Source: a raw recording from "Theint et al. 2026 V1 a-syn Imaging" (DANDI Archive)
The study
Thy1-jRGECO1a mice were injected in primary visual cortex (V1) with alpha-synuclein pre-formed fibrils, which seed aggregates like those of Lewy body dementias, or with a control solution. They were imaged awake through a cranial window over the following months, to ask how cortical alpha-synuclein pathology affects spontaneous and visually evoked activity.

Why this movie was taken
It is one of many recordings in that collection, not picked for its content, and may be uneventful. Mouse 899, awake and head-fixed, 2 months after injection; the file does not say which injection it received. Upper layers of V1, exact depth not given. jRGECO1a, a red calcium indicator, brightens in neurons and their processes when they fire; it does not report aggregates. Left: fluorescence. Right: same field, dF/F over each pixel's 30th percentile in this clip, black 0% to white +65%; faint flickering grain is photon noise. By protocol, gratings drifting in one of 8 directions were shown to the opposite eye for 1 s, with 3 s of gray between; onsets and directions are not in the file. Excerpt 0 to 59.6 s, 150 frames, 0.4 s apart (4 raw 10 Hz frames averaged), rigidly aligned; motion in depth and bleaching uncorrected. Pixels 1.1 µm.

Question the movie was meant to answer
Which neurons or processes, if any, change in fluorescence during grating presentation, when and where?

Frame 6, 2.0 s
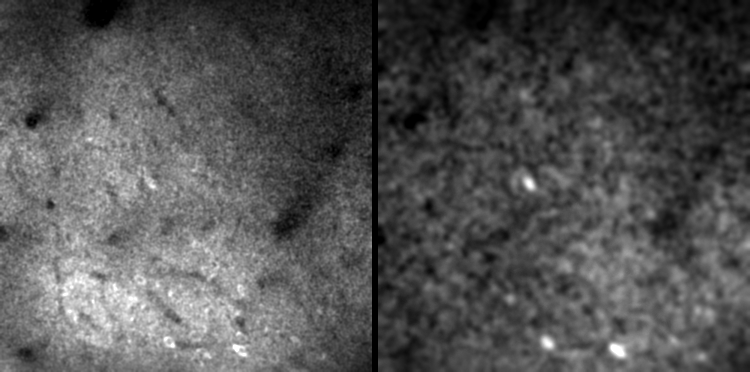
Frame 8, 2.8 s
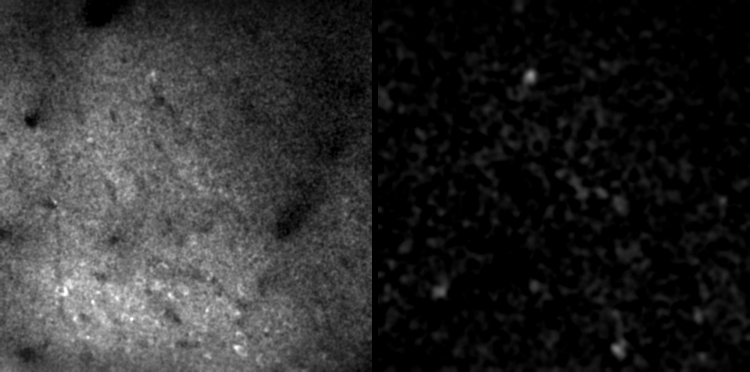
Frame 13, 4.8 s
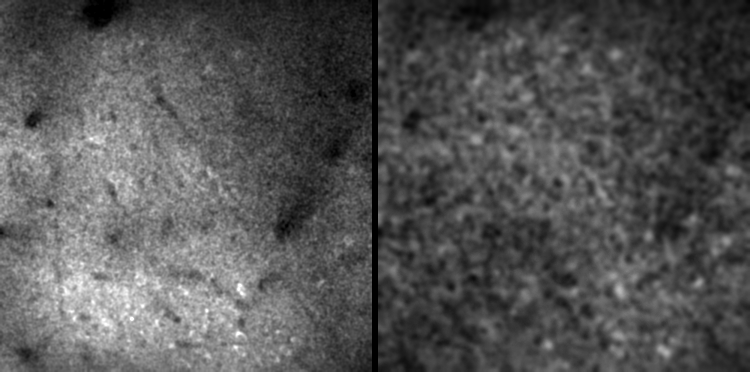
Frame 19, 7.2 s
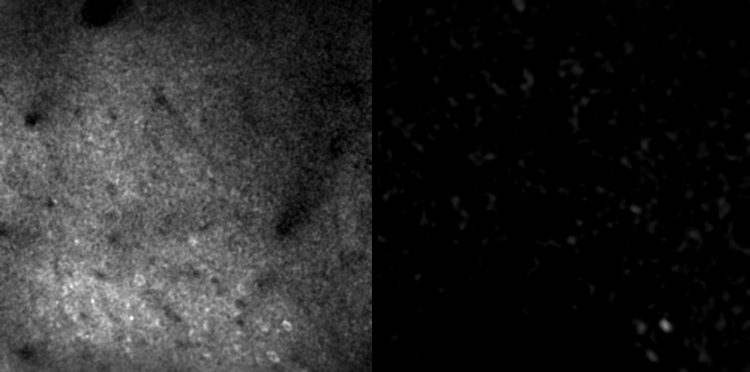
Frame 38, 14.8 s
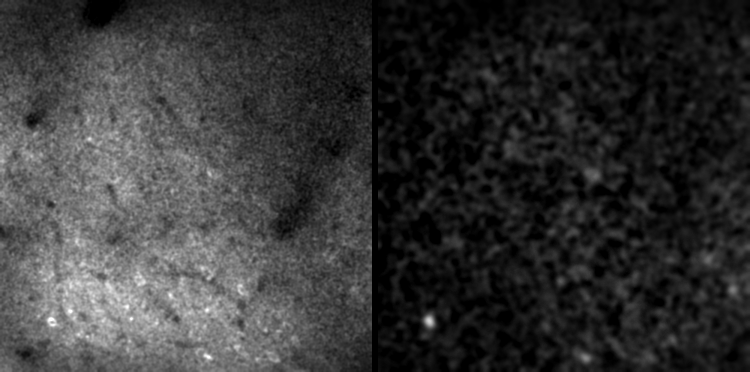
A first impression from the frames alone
Some pulses called off-phase may be grating-offset responses, paired with an onset pulse 1.2 to 1.6 s earlier. Frames and notes: neuropil pulses at 2.0, 6.0, 14.0, 38.0, 54.0 to 54.4 and 58.4 s all fall about 2.0 to 2.4 s into the 4 s bins. Several follow an earlier pulse closely: 4.8 then 6.0, 13.2 then 14.0, 52.8 then 54.0, 56.8 then 58.4 s. Established: V1 can respond at both stimulus onset and offset, and the gratings lasted 1 s. Inference: an onset volley near phase 0.8 s and an offset volley about 1.2 to 1.6 s later would explain many doublets without arousal. The pulses at 38.8 and 55.2 to 55.6 s do not fit, and the rises at 16.8 and 40.8 s lack a second pulse, so this is at best partial. The dip between pulses could also be adaptation within one response.

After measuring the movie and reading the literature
A second neuropil pulse, not shown stimulus-driven
In one recording of mouse visual cortex, 12 of 15 four-second cycles carry a local brightening about 1.2 seconds after the usual main one, but 0 of 5 other movies shows it significantly at that delay (three differ clearly, two are too noisy or borderline), and without stimulus times nobody can say it is a response to the grating switching off.

The deciding tests cannot be run: stimulus times are not in the files, every grating lasts 1 s by protocol, and no gray-only period is available. What follows is timing, not cause.

The first reader saw neuropil pulses 2.0-2.4 s into the 4 s bins and suggested responses to the grating turning off. The pulses are real: all six named ones are present, and 12 of 15 cycles have a local peak there. On average neuropil rises 12% at 0.8-1.2 s, falls to 5% at 1.6 s and returns to 9% at 2.0 s. Motion, structure change and additive light do not explain it.

The evidence for a locked second bump is mixed. Twelve of 15 beats a single-pulse simulation (mean 6.1; p=0.008, or 0.038 for any late window). By amplitude it does not: p=0.055 to 0.14, and only 9 of 15 cycles rise out of the dip (p=0.12). Folding at 3.8 or 4.1 s gives second bumps as large. Early and late pulses do not scale together (r=-0.02), and the doublet spacing is what shuffled data give.

Repetition fails at this delay: 0 of 5 other movies has a significant bump at +1.2 s. Three differ clearly from this one, but two do not, and the same-age sister recording is too noisy to count as absence. One of five, the same mouse at 5 months, has a second bump at +2.0 s, in neuropil and somata, though its per-cycle test is p=0.068. I first read the late map as unlike the early one; that came from shared frames, and independent halves show no distinct late pattern.

Processing could contribute. Each frame averages 0.4 s, so pulses 1.2 s apart are near the sampling limit, and 60 of 150 s gives only 15 cycles of mixed directions. That can turn chance fluctuations into a bump; it cannot create the individual field-wide pulses.

My best account is a grating-locked response on coherent ongoing neuropil fluctuations (45%), of a kind described in mouse V1 (PMC5519560). An offset response remains open (27%); the indicator is fast enough (PMC6181368).

The source paper could not be opened; the record mentions no offset responses. The nearest opened paper, PMC4537103, calls OFF responses well known and reports early and late activation, but for brief flashes. A confirmed offset pulse would be ordinary, so nothing new is established.

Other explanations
1) Grating-offset response, about 27%. For: a 1.2 s gap suits a 1 s grating; 12/15 cycles; indicator half-decay 110-180 ms (PMC6181368) can resolve it. Against: 0/5 repeats, three clearly different; no dependence on early size; no distinct late map or late cells (3 of 99 cells with two late events, maximum 2, chance 95% is 3).
2) Rebound after the main response, not offset-locked, about 14%. For: 1 of 5 movies (same mouse, 5 months) has a second bump at +2.0 s, prominence 4.45%, p 0.004, with soma events at both phases (29 and 38 of 179). Against: its per-cycle contrast is p=0.068; delay differs; the published late reactivation needs brief flashes.
3) One prolonged response with a dip at 1.6 s from adaptation or noise, about 11%. For: rise from the dip p=0.12; early and late maps agree as well as late with itself. Against: it outlasts 1 s; other movies' main pulse is largely over by +1.2 s.
4) Depth motion, light or display artefact, about 3%. Against: checks. The darkest vessel is clipped at the display floor and tests nothing.

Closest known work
Nearest: PMC4537103 (opened), Funayama 2015, awake mouse V1. Same: an early and a later activation after one visual stimulus; it also cites a shorter 'well-known OFF response'. Differs: 17-50 ms flashes; the late LFP response was not evident for flashes over 200 ms, while gratings here last 1 s; it has logged stimuli and single-cell recordings. Left as new: nothing established, only one movie's candidate second bump.
PMC5519560 (opened, passages): mouse V1 neuropil responds to moving gratings more reliably than somata and shares coherent stimulus-independent fluctuations. Same: field-wide signals, supports the leading account. Differs: no offset pulse in the passages returned.
PMC6181368 (opened, passages): Thy1-jRGECO1a half-decay 110-180 ms. Differs: no offset pulse in the passages returned.
PMC8643497 (not opened; abstract): cortical dysfunction in a fibril-seeded mouse; a different question.

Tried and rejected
Pairing by interval or size: rejected. Distinct late map: my first negative correlation came from shared frames and vanished in independent halves. Distinct late cells: 3 of 99, weak because events are few. Repeated direction order at 8 cycles: r=-0.05. Motion and additive light: checks. Fold period: the main bump is largest at 4.0 s, but second bumps of similar size also appear at 3.8 s (3.5%) and 4.1 s (3.2%), against 3.0% at 4.0 s, so the second bump is not specific to the stimulus period in this scan. No common stimulus clock across movies is available.

